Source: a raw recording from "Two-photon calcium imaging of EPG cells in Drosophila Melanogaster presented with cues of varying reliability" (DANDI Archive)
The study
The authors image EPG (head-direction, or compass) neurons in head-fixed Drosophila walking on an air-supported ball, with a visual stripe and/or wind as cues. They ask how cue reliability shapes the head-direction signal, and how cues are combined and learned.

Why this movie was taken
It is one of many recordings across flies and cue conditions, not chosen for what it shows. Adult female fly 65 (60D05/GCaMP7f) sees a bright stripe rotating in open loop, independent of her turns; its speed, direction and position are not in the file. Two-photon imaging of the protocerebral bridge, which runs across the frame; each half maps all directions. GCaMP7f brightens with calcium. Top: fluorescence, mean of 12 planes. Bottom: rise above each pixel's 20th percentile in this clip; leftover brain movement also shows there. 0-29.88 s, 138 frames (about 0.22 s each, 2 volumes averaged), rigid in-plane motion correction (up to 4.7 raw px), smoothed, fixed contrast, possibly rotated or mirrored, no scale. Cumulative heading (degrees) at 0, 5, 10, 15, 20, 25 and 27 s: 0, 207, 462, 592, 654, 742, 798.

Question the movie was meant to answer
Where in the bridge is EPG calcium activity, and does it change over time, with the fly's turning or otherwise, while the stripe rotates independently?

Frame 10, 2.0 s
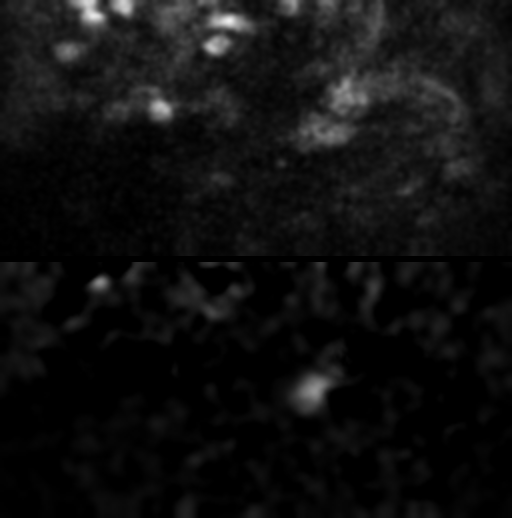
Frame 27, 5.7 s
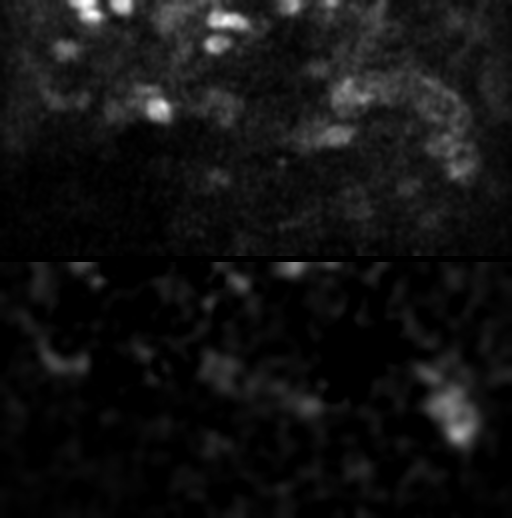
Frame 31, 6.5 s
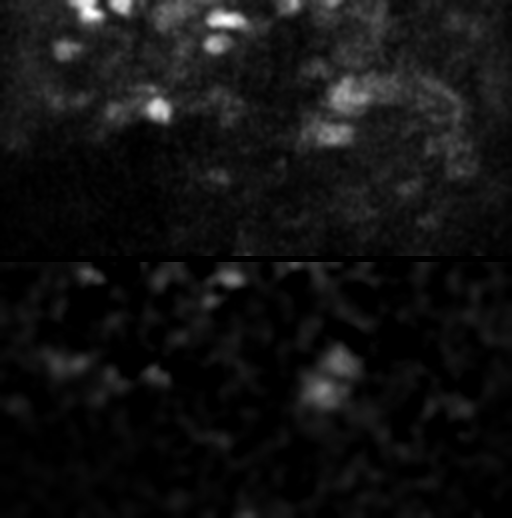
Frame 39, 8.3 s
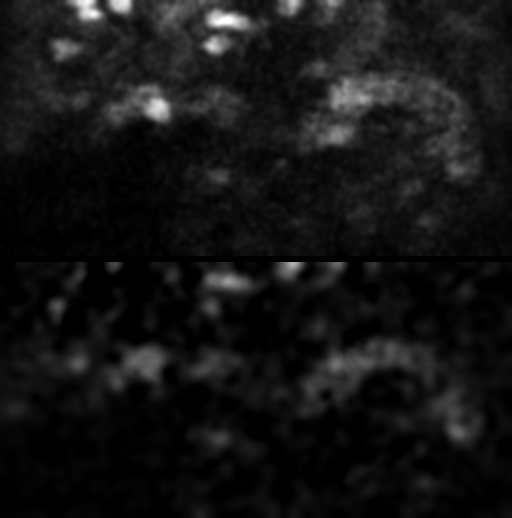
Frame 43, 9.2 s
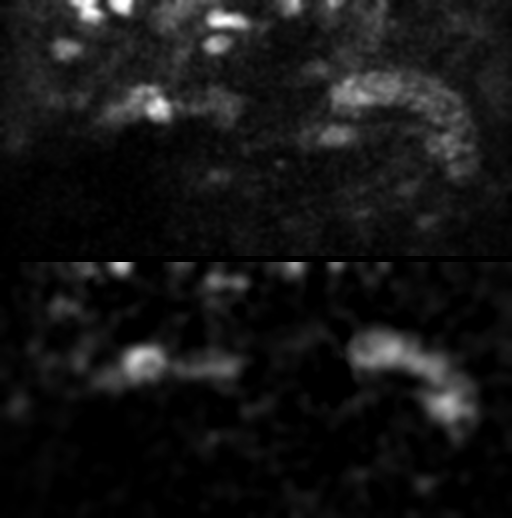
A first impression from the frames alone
Bump steps between the two ends of one half without crossing the arch, then steps back. Activity is at the medial site at 5.0 s, in the lateral limb at 5.7-5.9 s and at the medial site again by 6.5 s, with the middle of the arch dark. The bridge ends represent neighbouring directions in the known wiring, so this is probably a ring wrap. What is unexplained is the return: sampled heading keeps advancing, by 92 degrees between 6 and 7 s, the fastest listed second, while the bump goes back by about two glomeruli. Self-motion updating was overridden, failed, or masked by a brief unsampled counter-turn.

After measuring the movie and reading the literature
Fly compass shifts and returns, perhaps stripe-driven
In one recording of one fly, the compass signal briefly shifted about a quarter turn and came back while she kept turning the same way; a roughly four-second rhythm in the same clip suggests, but does not prove, that a stripe circling her was tugging on it.

A fly's compass neurons carry one bump of activity in each half of the protocerebral bridge, and the two ends of a half stand for neighbouring directions (established wiring). The first reader saw the bump step from the medial end to the lateral limb and back, against the fly's turning.

The test that would settle the cause, alignment with stripe position and fast yaw, cannot be run: neither is in the file.

What is seen is real, in one event of one fly. Medial activity fell from 0.58 to 0.12 while lateral rose from 0.10 to 0.68, over ten times the frame noise, with mid-arch nearly dark; by frame 31 it had reversed, about 90 degrees each way. Since heading rose while bump phase fell over the clip, the return opposes the heading-driven direction, though heading explains only 7% of bump velocity. Averaging 12 planes could let z-motion mimic a shift, but shift and focus proxies do not step. Averaging two volumes and 1 Hz heading do hide a brief counter-turn; the excerpt limits us to about seven cycles.

The clip also holds a rhythm of 3.94-3.98 s. One of seven listed stripe speeds is 90 degrees per second, and 90 is the best of the seven in lateral, medial and left-half signals (p=0.004-0.013), also with the event removed (p=0.005). Image-shift, focus and background controls do not prefer it. Three of four other open-loop movies, from two other flies, show strongly rhythmic bumps near 1.9 s, and one wind movie does not.

Several results go the other way. Linear detrending gives p=0.063, a free-period search p=0.075, cosine of phase peaks at 5.2 s, peak intervals include 8.1 s, and total brightness shares the rhythm (p=0.032). True phase excursions number three, at 5.8, 10.9 and 25.4 s, not one per cycle, and the same fly's other clip has many without rhythm. The step itself was shown in 0 of 5 other movies.

So a pull by the stripe on a bump also moved by turning is the best reading, at about 65%, and it is inferred. Wandering of a weak bump (20%) and a hidden counter-turn (12%) remain.

It would be a new case of a known kind. Fisher et al. 2022 state that with an open-loop stripe the bump often tracks poorly, probably because imposed rotation conflicts with self-motion; the source reports bumps sometimes following shifted cues. What is left is the time course of one such conflict.

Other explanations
1) Spontaneous wandering or decoding noise in a weak, low-contrast bump, about 20%. For: the same fly's other clip has many unrhythmic out-and-back phase steps, and heading explains little bump motion. Against: this event is more than 10 times frame noise and there is a rhythm at a listed stripe speed with the event left out.
2) Brief counter-turn at 5.9-6.5 s, unsampled at 1 Hz, about 12%. For: not testable here. Against: heading rises 29, 92 and 74 deg over 5-8 s, and heading holds only 5% of its detrended variance at 90 deg/s. For this single event it is not excluded.
3) Brain motion, focus or processing artefact, about 3%. For: the picture is a mean of 12 planes, so z-motion could fade one end and brighten another. Against: no step in shift or focus proxy at frames 24-31, and no 90 deg/s rhythm in those controls.
The first reader's 'overridden' matches the preferred reading; 'failed' is close to rival 1; 'masked counter-turn' is rival 2.

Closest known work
Nearest: PMC9729112 (Fisher et al. 2022; opened by keyword). EPG imaging with a stripe rotating in open loop; it says the bump rotates with the cue but often does not track accurately, probably because imposed rotation conflicts with self-motion signals. Same: stimulus type and the conflict. Differs: about 18 deg/s, dopamine stimulation, and no out-and-back steps described in passages read. What is left as new: only the time course of one such conflict in one fly, unproven.
PMC12321575 (source; opened): bump follows or ignores +/-120 deg cue jumps in closed loop.
PMC5306390 (opened by keyword): spiking model; bump slides or jumps to, and follows, a moving bar, as in Seelig and Jayaraman 2015. Differs: simulation.
PMC5440168 (opened by keyword): bump moved by the fly's turning, in darkness and closed loop.
PMC12724720 (opened by keyword) and PMC5328262 (opened by keyword): no matching test in passages read.

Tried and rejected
- Left half as an independent phase readout: its lateral limb is dark and a bright static spot dominates; only its right end was used.
- Stripe direction from the heading-plus-stripe regression: undecided (0.182 against 0.151).
- Net phase against heading in the same fly's other clip: unwrapping unreliable (-799 deg for +122 deg heading).
- Exact speed match in the 3 entrained movies: peaks at 185-189 deg/s, between listed 180 and 200; on the seven-speed test 15982103 gives only p=0.077, so nominal speeds are approximate.
- Earlier draft counted '5 of 5 movies' and treated every lateral peak as an excursion like this one: withdrawn after a check.
- Soma ROIs as inactive controls: they correlate with the bump signal (r 0.47-0.63).
- AR(1) noise may not describe the slow signal fully, so the p values are approximate; several signals were tested and are not independent.

